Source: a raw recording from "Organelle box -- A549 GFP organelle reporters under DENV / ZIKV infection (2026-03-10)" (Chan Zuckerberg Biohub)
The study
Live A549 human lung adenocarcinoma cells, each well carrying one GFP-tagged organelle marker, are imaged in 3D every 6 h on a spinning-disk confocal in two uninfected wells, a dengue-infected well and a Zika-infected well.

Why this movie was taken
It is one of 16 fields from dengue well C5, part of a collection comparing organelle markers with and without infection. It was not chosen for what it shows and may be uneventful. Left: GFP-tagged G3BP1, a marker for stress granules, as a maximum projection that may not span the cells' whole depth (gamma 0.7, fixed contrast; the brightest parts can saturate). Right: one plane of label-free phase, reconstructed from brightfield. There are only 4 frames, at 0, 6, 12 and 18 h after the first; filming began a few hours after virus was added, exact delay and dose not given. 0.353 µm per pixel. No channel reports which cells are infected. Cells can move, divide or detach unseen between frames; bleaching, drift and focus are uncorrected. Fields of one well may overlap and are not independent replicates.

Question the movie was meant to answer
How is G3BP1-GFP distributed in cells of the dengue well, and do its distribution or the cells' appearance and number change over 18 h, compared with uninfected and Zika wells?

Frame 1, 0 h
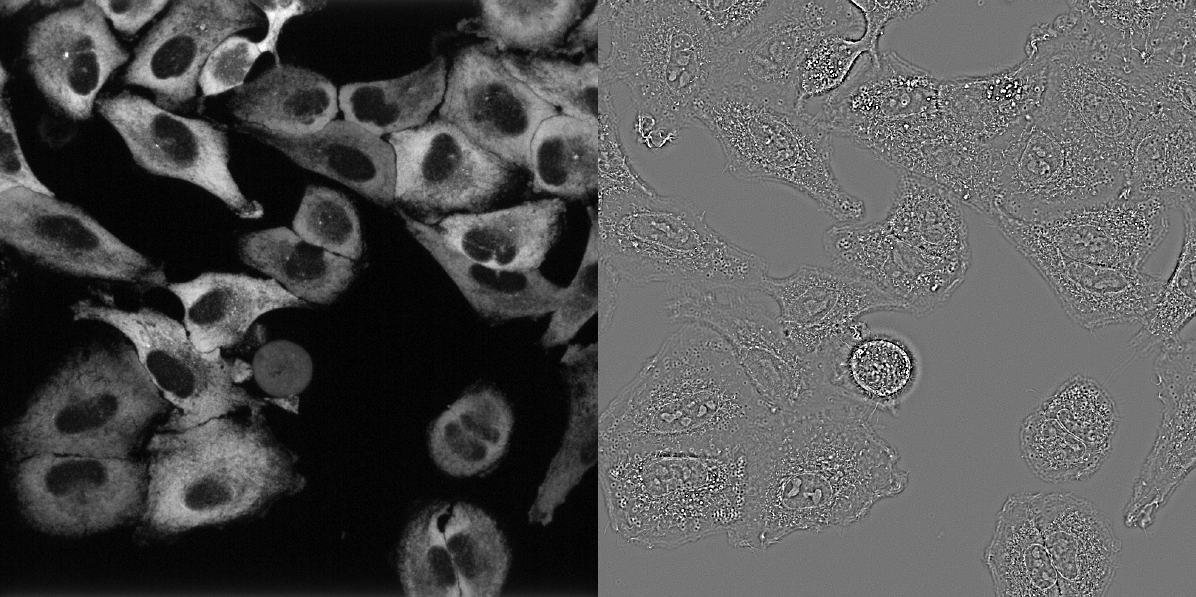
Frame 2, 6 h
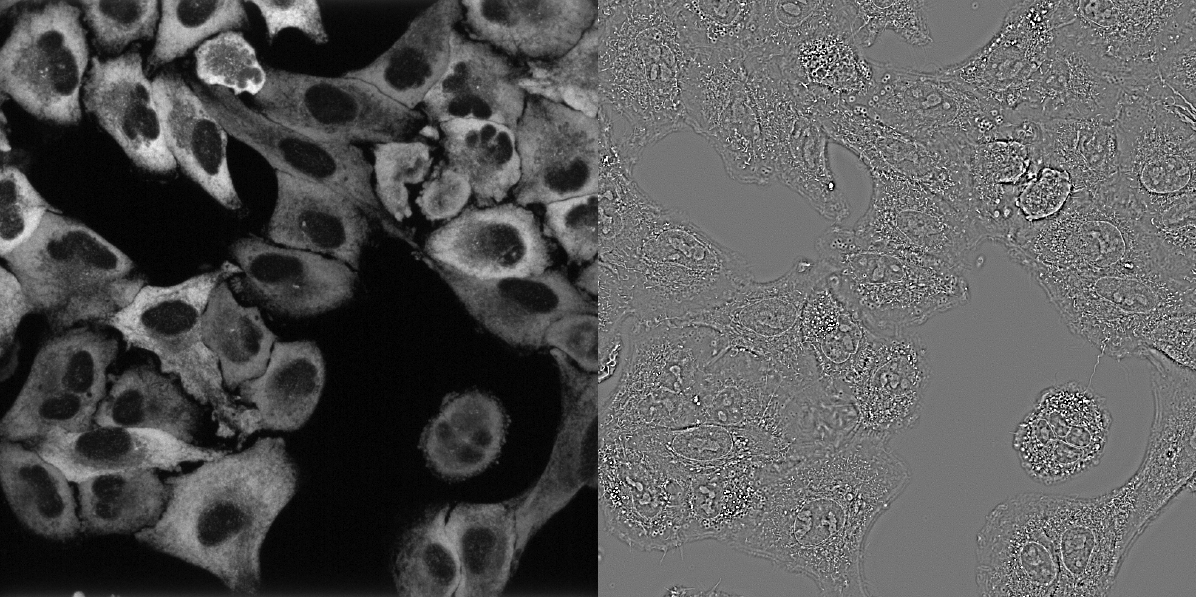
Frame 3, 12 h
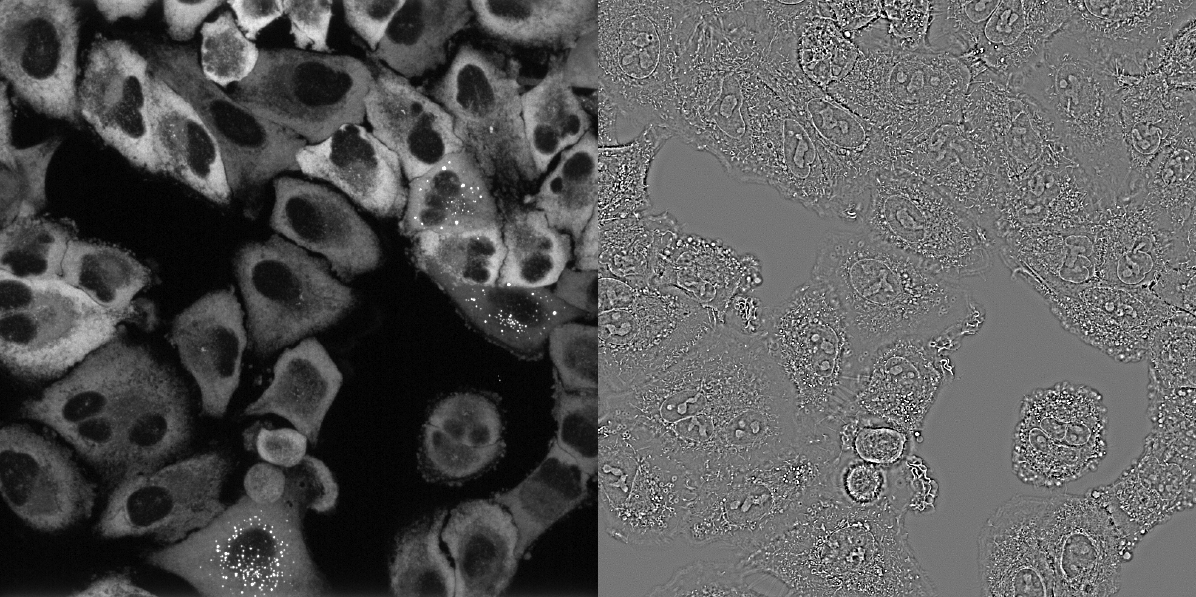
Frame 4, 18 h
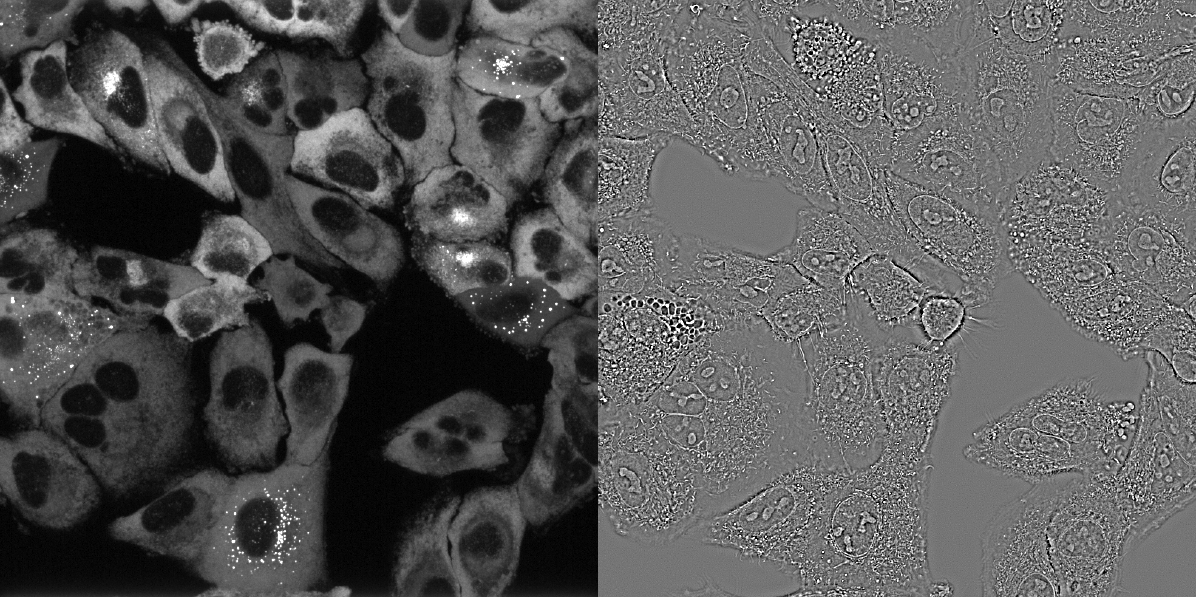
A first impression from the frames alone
G3BP1 builds a dense juxtanuclear patch in nuclear indentations, possibly by way of a smooth domain. Seen: by 18 h about six cells concentrate G3BP1 in one compact patch beside or within a nuclear indentation. One of these patches lies where only a smooth oval domain was present at 12 h. No patch exists at 0 or 6 h, and three uninfected fields lack them, whereas a second dengue field and a Zika field have them. Known: flavivirus replication membranes gather beside the nucleus, and G3BP1 can associate with viral RNA. Inference: G3BP1 may be recruited to a viral replication zone, or condensates may be carried to a centrosomal or aggresome-like site. This single-site accumulation is unlike textbook stress granules scattered through the cytoplasm.

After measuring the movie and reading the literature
Stress-granule protein gathers beside nuclei after virus exposure
In all four fields examined from wells given dengue or Zika virus, and in neither of two unexposed fields, some cells late on packed the stress-granule protein G3BP1 into one bright patch beside the nucleus; in three of nine patches looked at more closely, a smooth brighter zone was there six hours before.

What cannot be tested comes first: no channel marks virus, centrosome, ER or other granule proteins, there is no z-stack here, and frames are 6 h apart. Infection of the cells shown, recruitment to replication sites, and transport are therefore all untested.

The patches themselves are real. By eye, late compact G3BP1 patches beside the nucleus occur in 4 of 4 fields from virus wells and 0 of 2 uninfected fields. In the main field three are strong, and two or three weaker, fewer than the six first reported. Strong small G3BP1 spots rise in parallel, from 1.3-2.2 at 0 h to 24-58 per 10,000 square micrometres at 18 h in virus wells, against 2.0-2.6 in controls at 18 h. There is one well per virus, so this is consistency between fields rather than replication. My patch detector alone does not separate conditions: one obvious patch scores 1.71 while two uninfected hits score 1.67 and 1.73.

The route through a smooth zone is a minority finding. Of nine patches compared at 12 and 18 h, three follow a clear zone: main 1.98 to 4.95, DENV_4 1.95 to 4.31, ZIKV_11 2.21 to 3.95 times the surrounding ring. One is marginal, one contrary (dark at 12 h, 0.66, then bright at 18 h), three show no zone but uncertain identity, and one is untraceable. At least four zones gave no patch. A faint disc in an uninfected cell (1.12) overlaps the weaker zones. These cells were chosen by eye and give no rate.

The likeliest reading, at about 45%, is that infection triggers G3BP1-RNA condensates, some collecting in or around a remodelled juxtanuclear region. Supporting it, Zika dsRNA strongly colocalises with G3BP1 (PMC6613768) and Zika forms perinuclear compartments rich in sfRNA (PMC13336449). Against it, G3BP1 was not enriched in Zika or West Nile replication organelles in RNase L-knockout A549 cells (PMC10830107). An ordinary rival, about 35%, is that antiviral granules known in A549 cells (PMC7008361) gather at a centrosome-like site.

Maximum projection could merge granules from several depths or turn thickness into a smooth zone; it would not easily confine granules to virus wells. The record reports nothing on this. G3BP1 association with flavivirus RNA is known. What is left as new is a live order of events in three cells, which needs viral and centrosome stains and faster filming.

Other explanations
1. Ordinary antiviral granules (stress granules or RNase L-dependent bodies) gathered at a centrosome- or aggresome-like site, with no special relation to replication membranes (about 35%). For: A549 cells form small punctate G3BP1 RLBs after dsRNA; RLBs are reported in flavivirus infection; patch texture is granular; likely precursors of three patches showed no zone and some already held granules. Against: three cells had a smooth zone without bright granules 6 h before; 6 h gaps leave transport possible. Microtubule and centrosome tests cannot be run here.
2. Virus-triggered aggregation of the GFP fusion in stressed cells (about 10%). For: no endogenous G3BP1 stain. Against: by eye, uninfected cells of similar or greater brightness lack patches, and most patch cells are attached and spread.
3. Projection, thickness or normal centrosome/Golgi geometry, or another well effect unrelated to virus (about 10% for the bright patches; about 35% for the weaker smooth zones). An uninfected cell shows a juxtanuclear disc (1.12), and only two control sites were measured this way. Thickness alone is unlikely to make granular 4-5 fold patches. Saturation clips the patches and does not create them.

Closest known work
Nearest: PMC6613768 (opened). Fixed ZIKV-infected cells: strong colocalisation of G3BP1 with dsRNA, and G3BP1 in replication-complex fractions. Same: G3BP1 redistribution during flavivirus infection. Differs: viral sites identified; no live sequence. Left as new: only the live timing, in three cells, of a smooth zone followed by a patch, and the late single patch with dengue as well as Zika.
PMC10830107 (opened): RNase L-knockout A549 at 24 h; SGs in 10% of ZIKV- and 40% of WNV-infected cells, without viral RNA enrichment; G3BP1 not enriched in replication organelles. Contrary to recruitment. The RNase L status of the present cells is not stated.
PMC4081823 (opened): DENV-2 in HuH-7; sfRNA targets G3BP1; fixed-cell puncta colocalising with viral 3'UTR signal.
PMC7008361 (opened): RLBs in A549 after dsRNA, filmed live; small dispersed bodies.
PMC11234502 (opened): review; RLBs hold sfRNA in dengue, Zika and West Nile infection.
PMC13336449 (opened): ZIKV in A549; perinuclear compartment with concentrated sfRNA; G3BP1 associates with sfRNA.
PMC10766649 (opened): ZIKV gathers cytoskeleton and ER near the nucleus; no G3BP1.
PMC12282152 (abstract only): an arterivirus recruits G3BP1 to replication sites without true SGs.
The opened papers were read as passages around search words, not in full.

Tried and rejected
Four loose automated detectors mostly found thick cytoplasm and cell edges; a check failed; the a check detector still overlaps between conditions and its cut was post hoc. Phase at the sites is not diagnostic: granular juxtanuclear fields occur in controls as well. No blinded per-cell count of zones or patches was made; the 9 patches and 4 patchless zones were picked by eye, so they give no population rate. Four listed fields were not opened (DENV_10, ZIKV_3, uninfected2_15, uninfected1_4).
Projection: only a maximum projection was available. It could make granules at different depths look like one compact patch, and could make a thick region look like a smooth zone. It would be unlikely to restrict granules to virus wells. The z-stack test named by the first reader could not be run. The linearisation assumes the stated gamma; averaging and 6 h sampling hide intermediate steps.

